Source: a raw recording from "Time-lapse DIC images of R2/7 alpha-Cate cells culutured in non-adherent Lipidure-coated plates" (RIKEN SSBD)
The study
The authors compared the behaviour of three dissociated epithelial cell lines kept in suspension in non-adherent, Lipidure-coated 96-well U-bottom plates. The project title names human R2/7 alpha-Cate cells, but this movie shows EpH4, a mouse mammary gland epithelial line.

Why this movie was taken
It is one well of the comparison; an MDCK II (dog kidney) well was filmed at another stage position of the same acquisition and is a different line, not a replicate. Cells are untreated, in DMEM with 10% serum; no drug, matrix or stimulus is recorded. Grey is transmitted light (recorded as DIC), 10x, one focal plane, no fluorescence. Left: whole field, 672 x 512 pixels, 1.30 µm per pixel (the archive lists 1.19). Right: a fixed region of the same frame enlarged 2x, 0.65 µm per pixel, 332 µm wide. 49 frames, one every 30 min, 0 to 24 h; imaging began after 1-2 h of settling. Seeding number is unknown. The curved bottom lets gravity draw cells toward its lowest point. Uneven shading and stationary blurred rings are probably optical. Contrast is fixed; there is no registration or background correction. Events between frames or out of focus may be missed.

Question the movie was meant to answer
How do the positions, contacts and grouping of EpH4 cells change, if at all, over 24 h without an adhesive surface?

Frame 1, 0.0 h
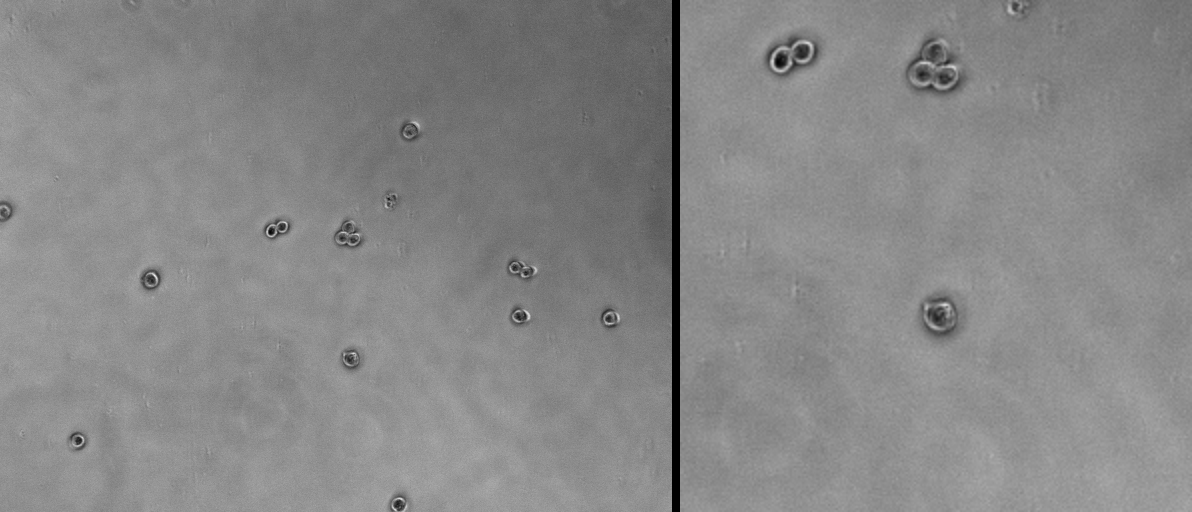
EpH4 cells are mouse mammary epithelial cells that normally spread on matrix through integrins and join their neighbours through E-cadherin, which α- and β-catenin link to cortical actin. Dissociation has separated most of them, and the Lipidure coating should deny their integrins a foothold, so crawling by traction should be largely unavailable. Cell–cell adhesion should still work in serum-containing medium with calcium, but it needs the cells to touch first. Here the encounters could come from gravity drawing cells down the curved bottom, from medium flow, or from movements the cells generate themselves. The experiment asks whether such sparse cells gather and stay together, and prolonged loss of anchorage may also test their survival.

At the start the population is dispersed and unspread. About eight cells are alone, most of them round with no visible lamellipodia, as expected when cortical tension is not opposed by adhesion to a substrate. The enlarged single cell has a slightly angular edge and a granular interior. Two pairs and a triplet are already in contact, but their cells keep rounded outlines with narrow junctions, so the contacts look uncompacted. They could be recent encounters, incompletely dissociated cells or daughters of a division; one frame cannot tell. A smaller granular body near the triplet is possibly a dying cell or fragment.

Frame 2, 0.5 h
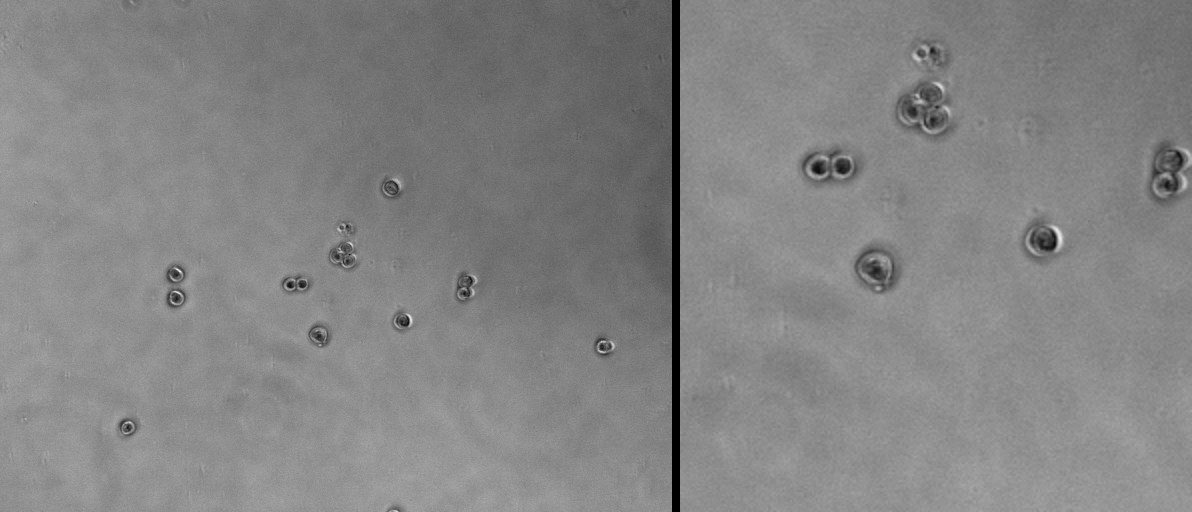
The cells are being gathered inward, most likely by gravity carrying them down the curved bottom. Cells from opposite sides of the field converge on its middle: the upper single cell and left-hand pair come down, the right-hand pair moves left, and the large single cell moves up. Likely matches give shifts of about 25–80 µm in 30 min, some possibly larger. One uniform flow or a stage shift would not bring them together from several directions, and the cells remain round without lamellipodia, so crawling is an unlikely driver, though convergent flow could contribute.

The pairs and the triplet have apparently travelled and turned as units, which suggests their contacts hold, probably through cadherin, but simple co-transport is possible. Their outlines remain distinct, with no clear compaction. Two left-hand cells now lie close but not touching. The large single cell has a small bleb-like bump, perhaps cortical. The granular body beside the triplet now looks like several small pieces, supporting a dying cell or fragments.

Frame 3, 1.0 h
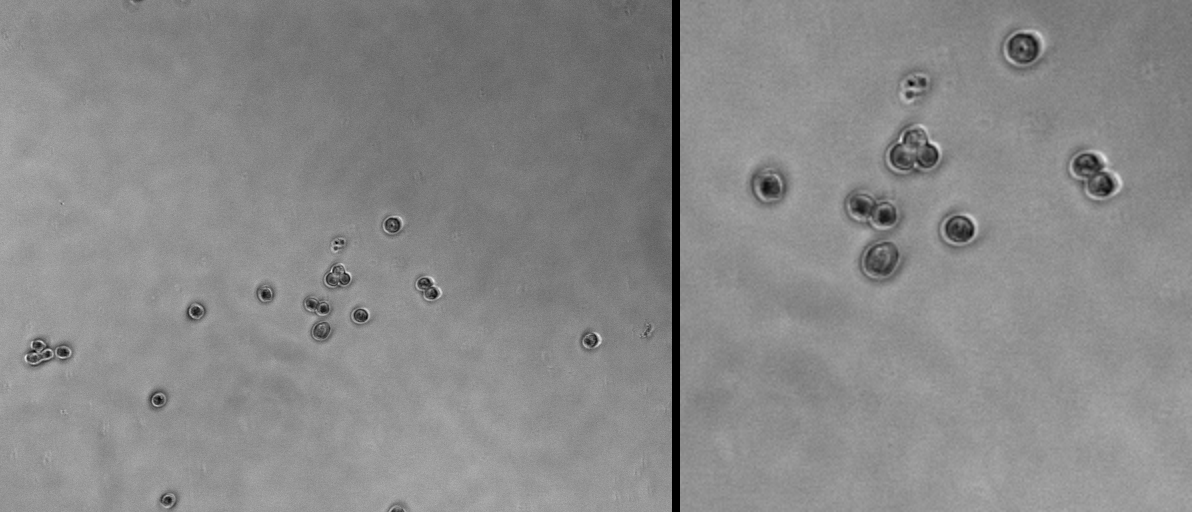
The EpH4 cells are still being funnelled toward the lowest part of the well. The central large cell shifts only about 7 µm, while the likely matches for the right-hand pair, the upper single cell and the lower-left single cell each come in by about 50 µm. Slower drift near the middle fits gravity on a curved bottom, though flow may add to it. New arrivals include a loose group of about four cells at the left margin.

The central pair and triplet travel intact, which strengthens the case for real adhesion. The two left-hand cells that were close but not touching have apparently separated, now probably about 90 µm apart, so proximity alone does not hold cells together. The triplet's cells fit more closely, perhaps from early contact widening or a changed viewing angle, but its outline stays lobed and uncompacted.

The pair has come close to the large cell, but a gap remains. That cell's bump is no longer visible, compatible with a retracted bleb or rotation. The fragmented body remains in pieces.

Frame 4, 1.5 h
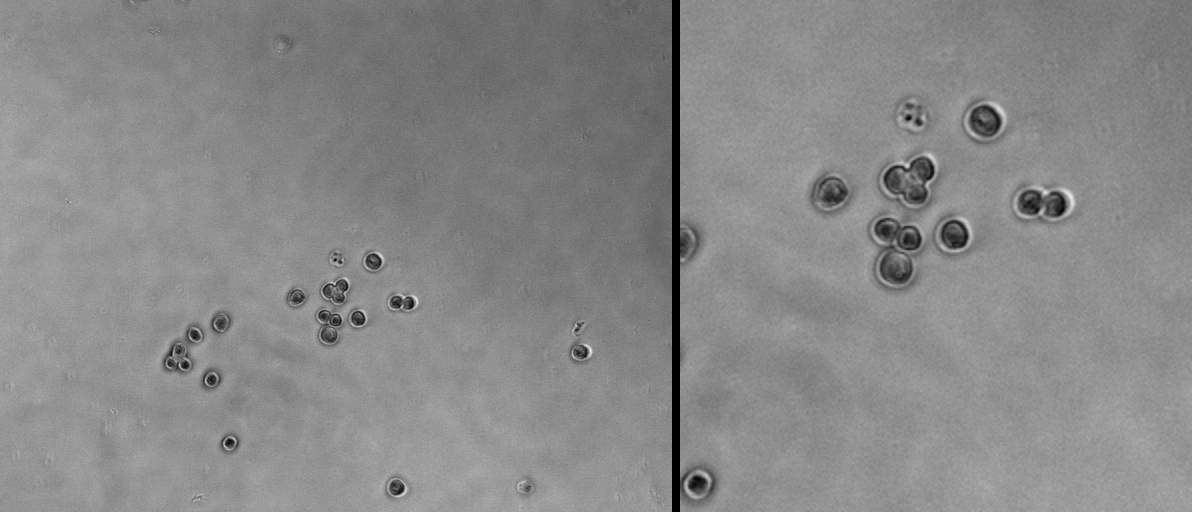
The EpH4 cells are still being concentrated at the well bottom, and the inner ones now slow as they crowd together. The right-hand pair comes in by about 40 µm and the upper single cell by about 50 µm, but the large cell and the single cell beside it shift only about 5–10 µm. At far left, the likely match for the incoming group travels roughly 180 µm, as expected on a steeper slope. The lone right-hand cell moves only about 20 µm, so flow or uneven resistance may also matter.

Transport has apparently brought the large cell into contact with the central pair, although touching does not yet show adhesion. Both pairs and the triplet persist while turning, supporting cohesion. The left-hand group apparently arrives as three joined cells plus one separated cell, so its looser fourth member was probably not held. Outlines remain lobed, without clear compaction.

The fragmented body now shows dark granules within a pale, rounded outline, which suggests one dying cell rather than loose pieces.

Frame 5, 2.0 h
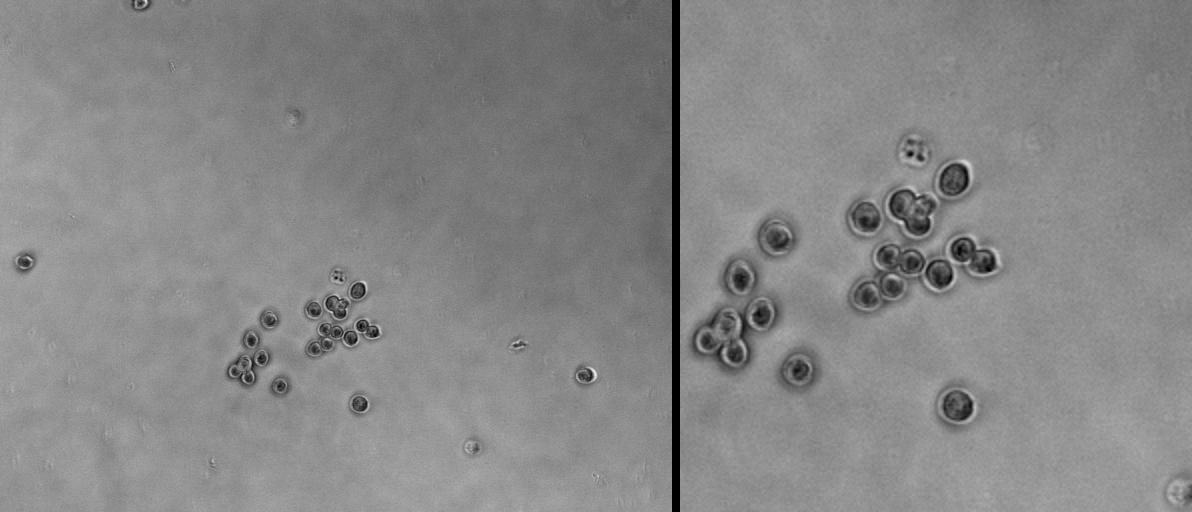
One EpH4 cell has probably divided. The large cell below the central pair is gone, and two smaller touching cells sit where it should have drifted. Their combined apparent volume roughly matches the large cell, and the nearby arrivals can be matched without supplying the extra one. No furrow was caught, so a newcomer remains possible. If it did divide, lack of anchorage has not prevented this cell from completing cytokinesis, and its earlier size may partly reflect preparation for mitosis. Such a pair also arises without aggregation.

Gathering continues, with inner cells shifting about 20–30 µm, the right-hand pair nearly 60 µm, and the left-hand group about 80 µm. The pairs and both triplets stay together. The nearby single cell now abuts the central pair, and the right-hand pair closes in, but outlines remain rounded and uncompacted. One central-triplet cell looks paler and irregular, perhaps blebbing, dying or partly overlapped. The granular dying body persists.

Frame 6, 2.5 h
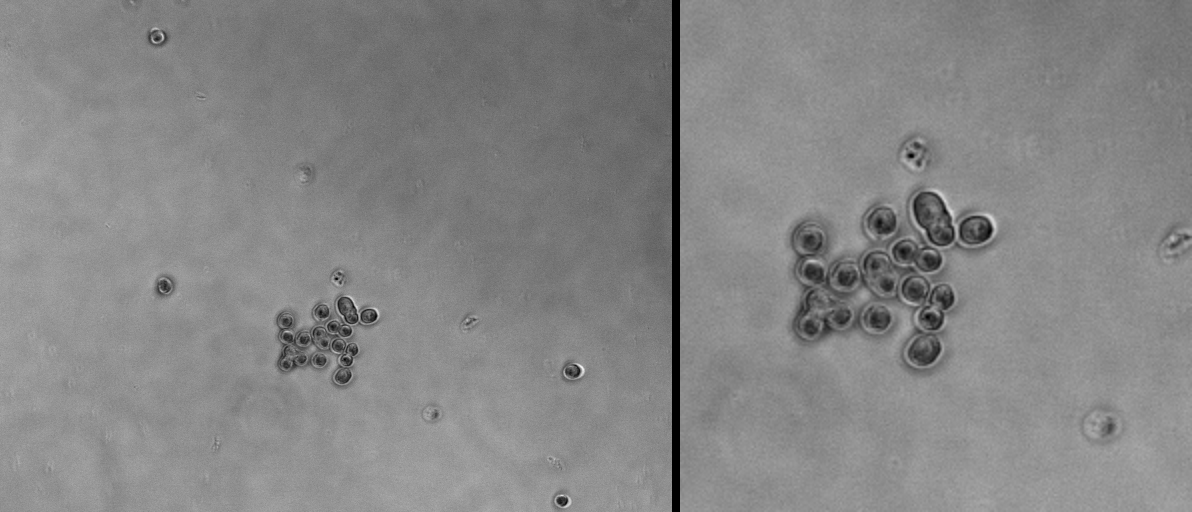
The EpH4 cells are changing from mere gathering to closer joining in places. Two outlines have smoothed: the presumed daughters below the former central pair probably now share one oval contour with two dark interiors, and two cells of the central triplet have apparently drawn into a single elongated body. This is the first reasonable sign of compaction. Known cadherin-based adhesion could do this by widening the contact while cortical tension drops there, but rotation or overlap could mimic it. The smooth triplet also argues against its pale member having been dying.

Gravity has probably brought the left-hand group in by about 50–60 µm, so both groups now form one loose patch of about 20 cells. That number matches the previous frame, so no new division is needed. Gaps and notched junctions persist elsewhere, so contact does not compact all cells at once. Another single cell comes in from far left by about 180 µm, while the granular dying body barely shifts and stays outside.

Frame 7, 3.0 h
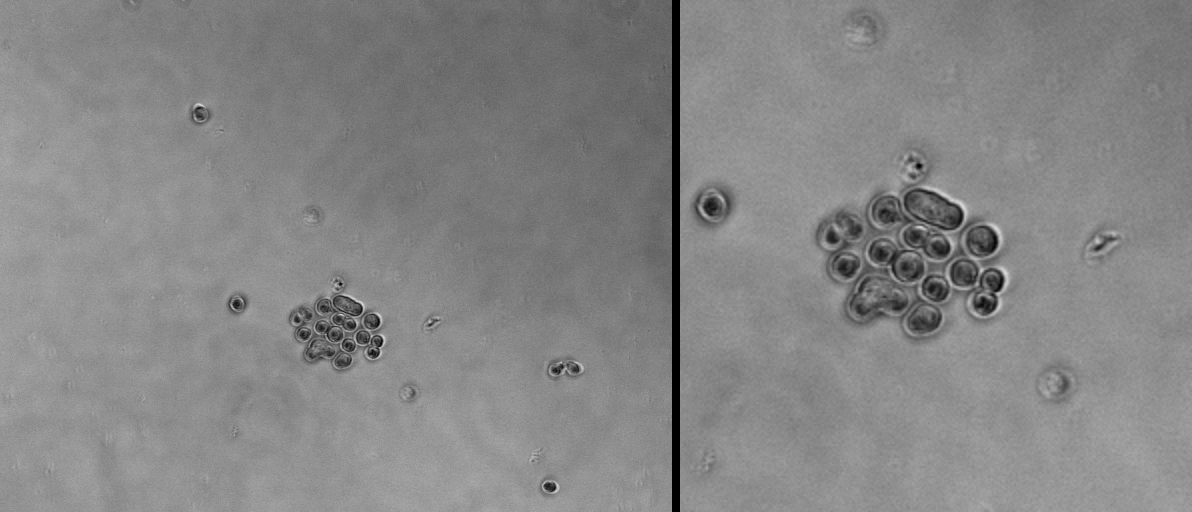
The EpH4 cells within the older small groups are now compacting, while the patch as a whole remains loosely packed. The central triplet has drawn its notched third cell into one smooth elongated body, and the lower-left trio has filled its gaps to form a kidney-shaped mass. Contact widening by cadherin adhesion and local relaxation of the actin cortex probably drives this. Two groups rounding together makes chance overlap less likely, though α-catenin and cadherin are not visible here. Neighbours delivered more recently keep round outlines, so strengthening a contact seems slower than making one.

The two-interior oval reported at 2.5 h cannot be followed securely; it may have turned end-on or resolved into two round cells, so its compaction now looks doubtful.

Gravity still probably gathers stragglers, with two left-hand singles moving in about 95–110 µm and the left side of the patch closing up. The isolated right-hand cell has probably divided: two smaller touching cells now lie almost where it was, and the only other cell near it is still accounted for. No furrow was caught, and a newcomer from beyond the field remains possible.

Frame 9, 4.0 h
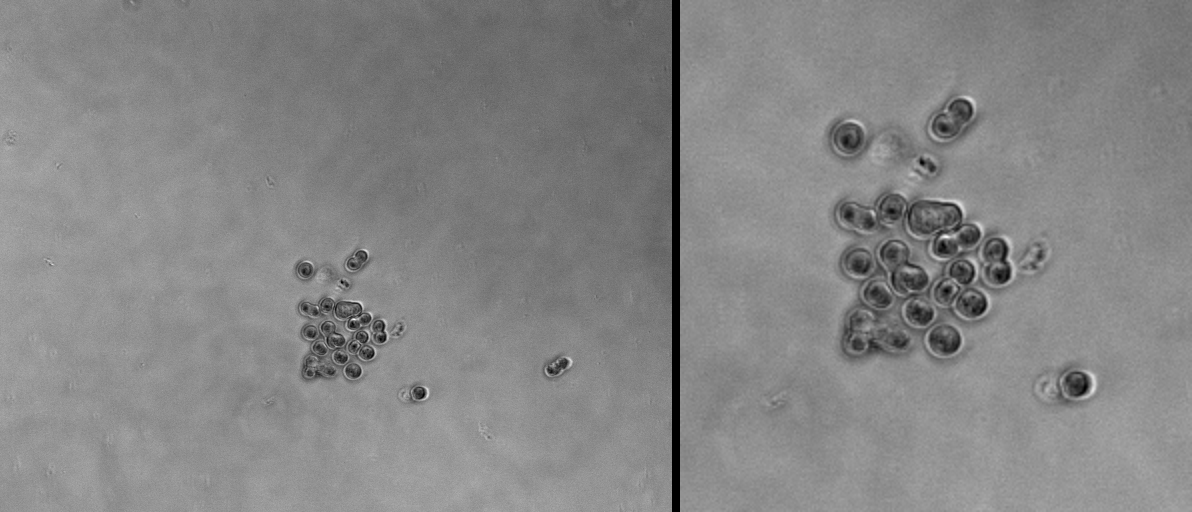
The EpH4 cells are still being gathered, but their close packing is uneven and reversible. The upper triplet became notched again, then formed a shorter, broader body, so its cohesion persists while its shape shifts or turns. In contrast, the lower-left trio opened into separate lobes with bright granular material between them and now forms a ragged, paler mass. One member may be blebbing or dying, although rolling or defocus could contribute. I read that trio as compacted at 3.0 h; that is now doubtful.

Two central neighbours now share a broader contact, probably through cadherin adhesion. At the right edge, one large cell has probably divided, since two smaller touching cells replaced it and turned together; no furrow was caught.

Gravity probably brings in the upper-left single cell, slowing from about 150 to 100 µm per 30 min, and the lower-right one, from 150 to 60. A new pair arrives from above, but the far-right pair turns and barely advances, perhaps through local drag or weak sticking.

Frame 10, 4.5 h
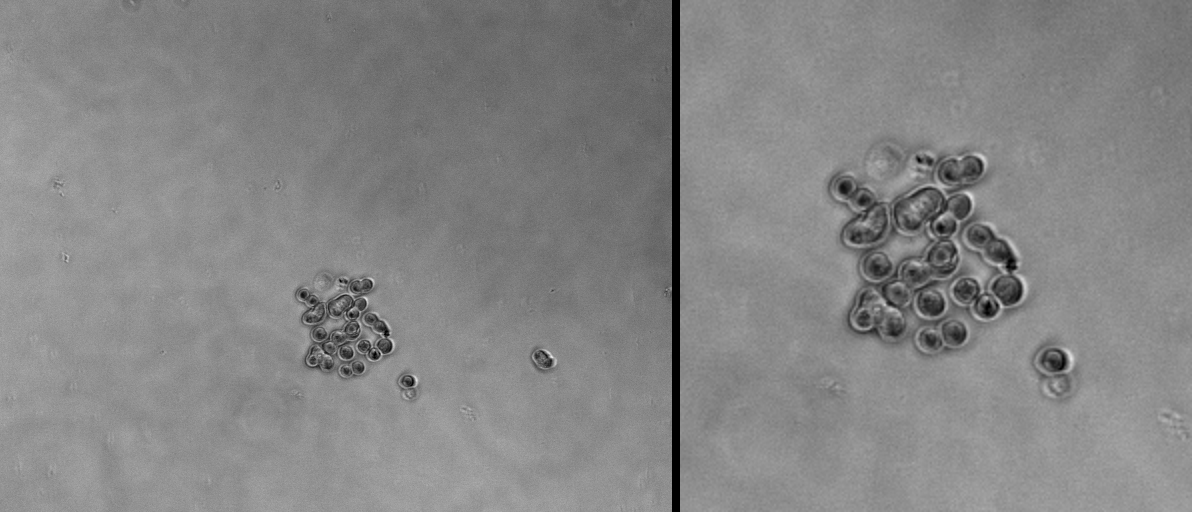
The EpH4 cells are consolidating within small groups, and one has probably divided. The large cell at the patch's lower edge is replaced, almost in place, by two smaller touching cells whose combined apparent volume roughly matches it. No furrow was caught.

The upper triplet keeps a smooth, elongated outline, and a kidney-shaped body appears on its left, perhaps from neighbours widening a cadherin contact. Its members are uncertain: the old left doublet and its neighbour may have compacted while the incoming upper-left cell divided, or that arrival may have joined the neighbour while the doublet turned. The lower-left trio looks fuller and less ragged, weakening the 4.0 h suggestion of death in favour of rolling or defocus.

Open spaces remain between groups, so the patch itself has not compacted. Gravity probably brings the upper pair in by about 35 µm. The lower-right cell slows to about 20 µm as it passes from one side of a pale, cell-sized body to another. That body drifted in earlier and has hardly moved since 3.0 h, so it is probably a dead or dying cell stuck to the coating, and the live cell may be catching on it. The far-right pair now looks oval, through compaction or turning.

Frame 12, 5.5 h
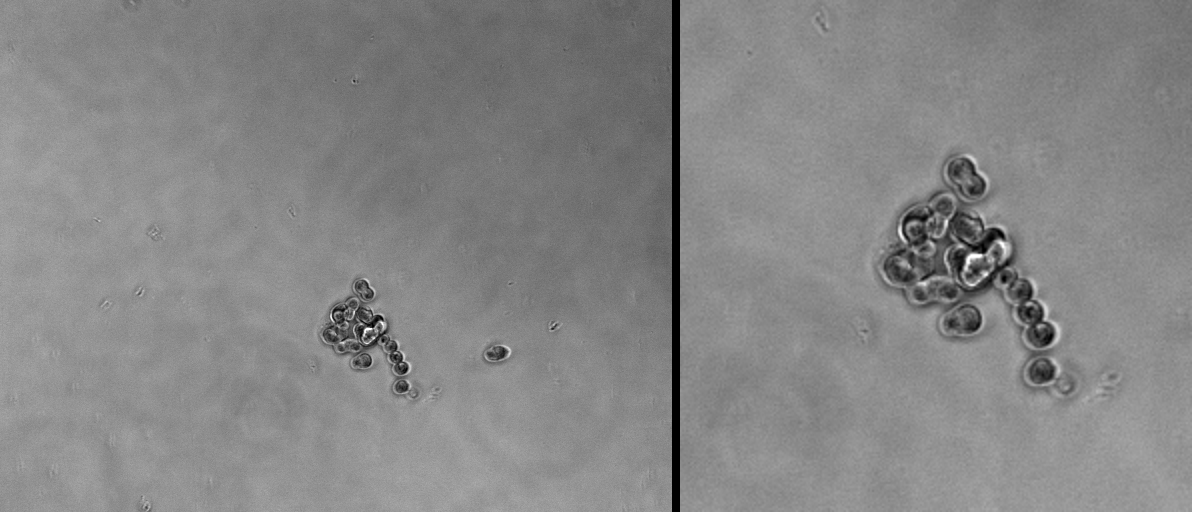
The EpH4 cells are now turning their loose, flat patch into a smaller, partly stacked cluster. The lower half crowds together first; between 5.0 and 5.5 h the upper and left parts draw in too. The main body shrinks from roughly 130 µm across to about 80 µm, and its outlines overlap at different focal heights. Fewer countable cells therefore need not mean cell loss. Gravity probably helps pile them up, but cadherin contacts pulled by cortical actomyosin could draw linked cells inward.

Not every cell follows. Four cells form a chain at the lower right, and its outer cell, if correctly matched, has moved outward by nearly 40 µm, which simple inward settling does not explain. Narrow contacts apparently hold this strand as the cluster rearranges, though flow could align it. Pairs above and below remain outside the main cluster, and a central gap persists, so compaction is incomplete.

The far-right pair now advances about 60 µm, so its earlier stall was temporary. The dying body is no longer identifiable.

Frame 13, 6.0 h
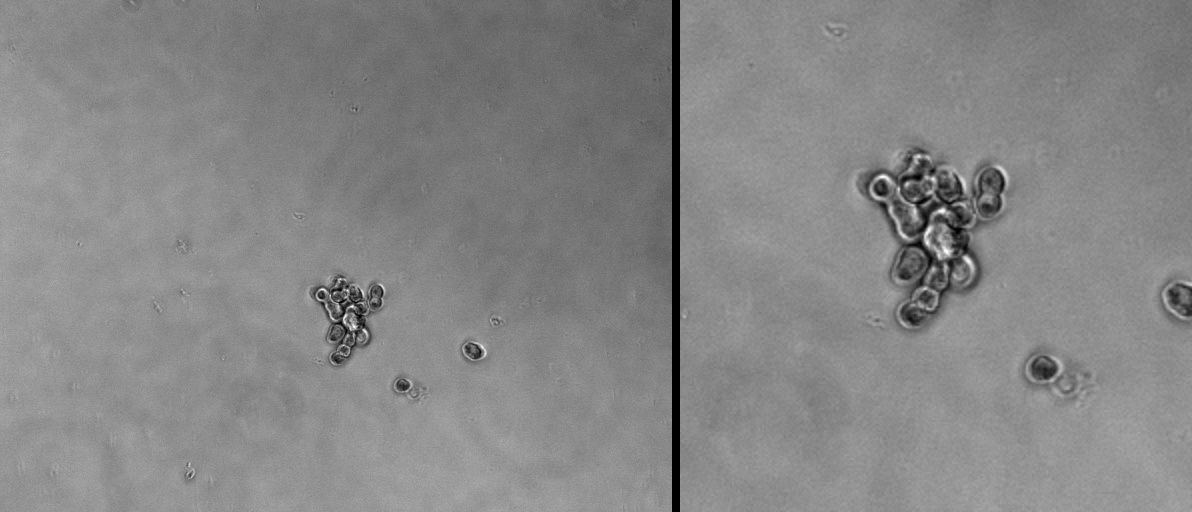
The EpH4 cluster has reorganised largely as a linked aggregate, probably turning clockwise. The upper pair lies farther right, the lower oval pair now seems to sit on the left flank, and a three-cell tail points down and left where the four-cell chain probably swung round. Its fourth cell may have been drawn into the body or hidden, so identities are tentative. Such turning would need contacts that transmit force, plausibly cadherin junctions coupled to actin. Flow or uneven settling could supply the torque, or actomyosin could pull within the cluster.

Cells now fill much of the former central gap, but the cluster is taller than wide, about 115 by 75 µm, and still lobed. This is rearrangement more than uniform compaction. The separate lower-right cell barely moves, so it was not firmly tethered to the chain, and its pale body stays beside it. The far-right pair advances another 30 µm, probably by settling.

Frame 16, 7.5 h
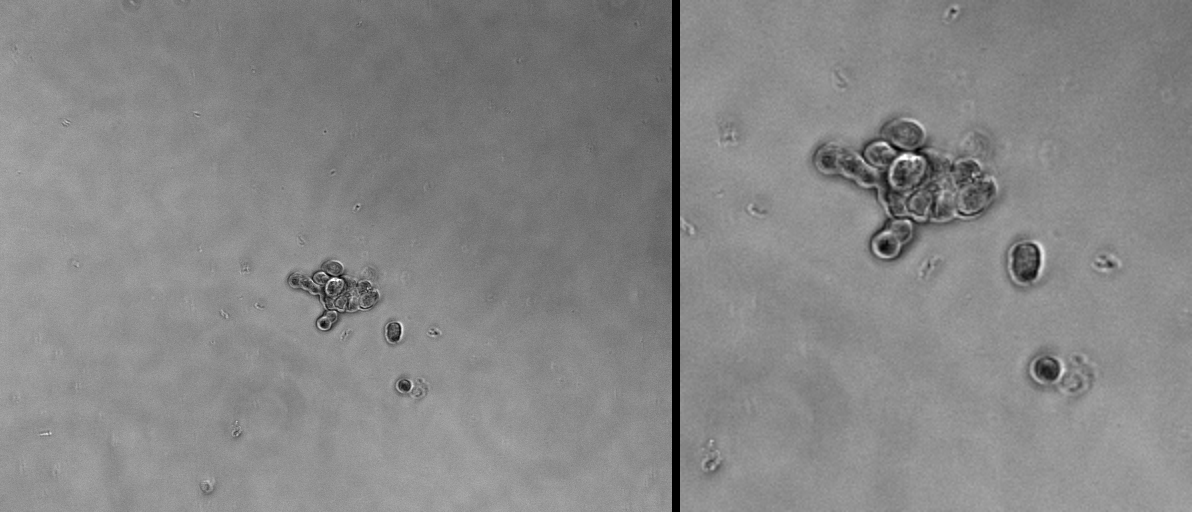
The EpH4 cluster is turning clockwise largely as one linked body, which supports the rotation proposed at 6.0 h. Its tail swings from pointing down to pointing left, by roughly 80°, fastest between 6.5 and 7.0 h. The outlying pair, if correctly matched, travels much farther round, from the upper right to the lower left, and ends up joined through one cell. The cluster is therefore deforming too, probably by rolling and sliding at contacts that hold yet can remodel. A fragment just below does not circle with it, which weakens a simple vortex, although it could lie at another height. Uneven settling or cortical actomyosin pulling through cadherin junctions remain possible.

By 7.5 h the right half has a smoother shared lower edge and flatter boundaries between cells, suggesting local contact widening, while the tail and left cells stay lobed.

The far-right doublet approaches by about 60, then 27, then 20 µm per 30 min, as settling on a flattening slope predicts. It now looks like one smooth oval, so compaction is plausible. The lower-right single cell stays almost fixed, perhaps weakly stuck.

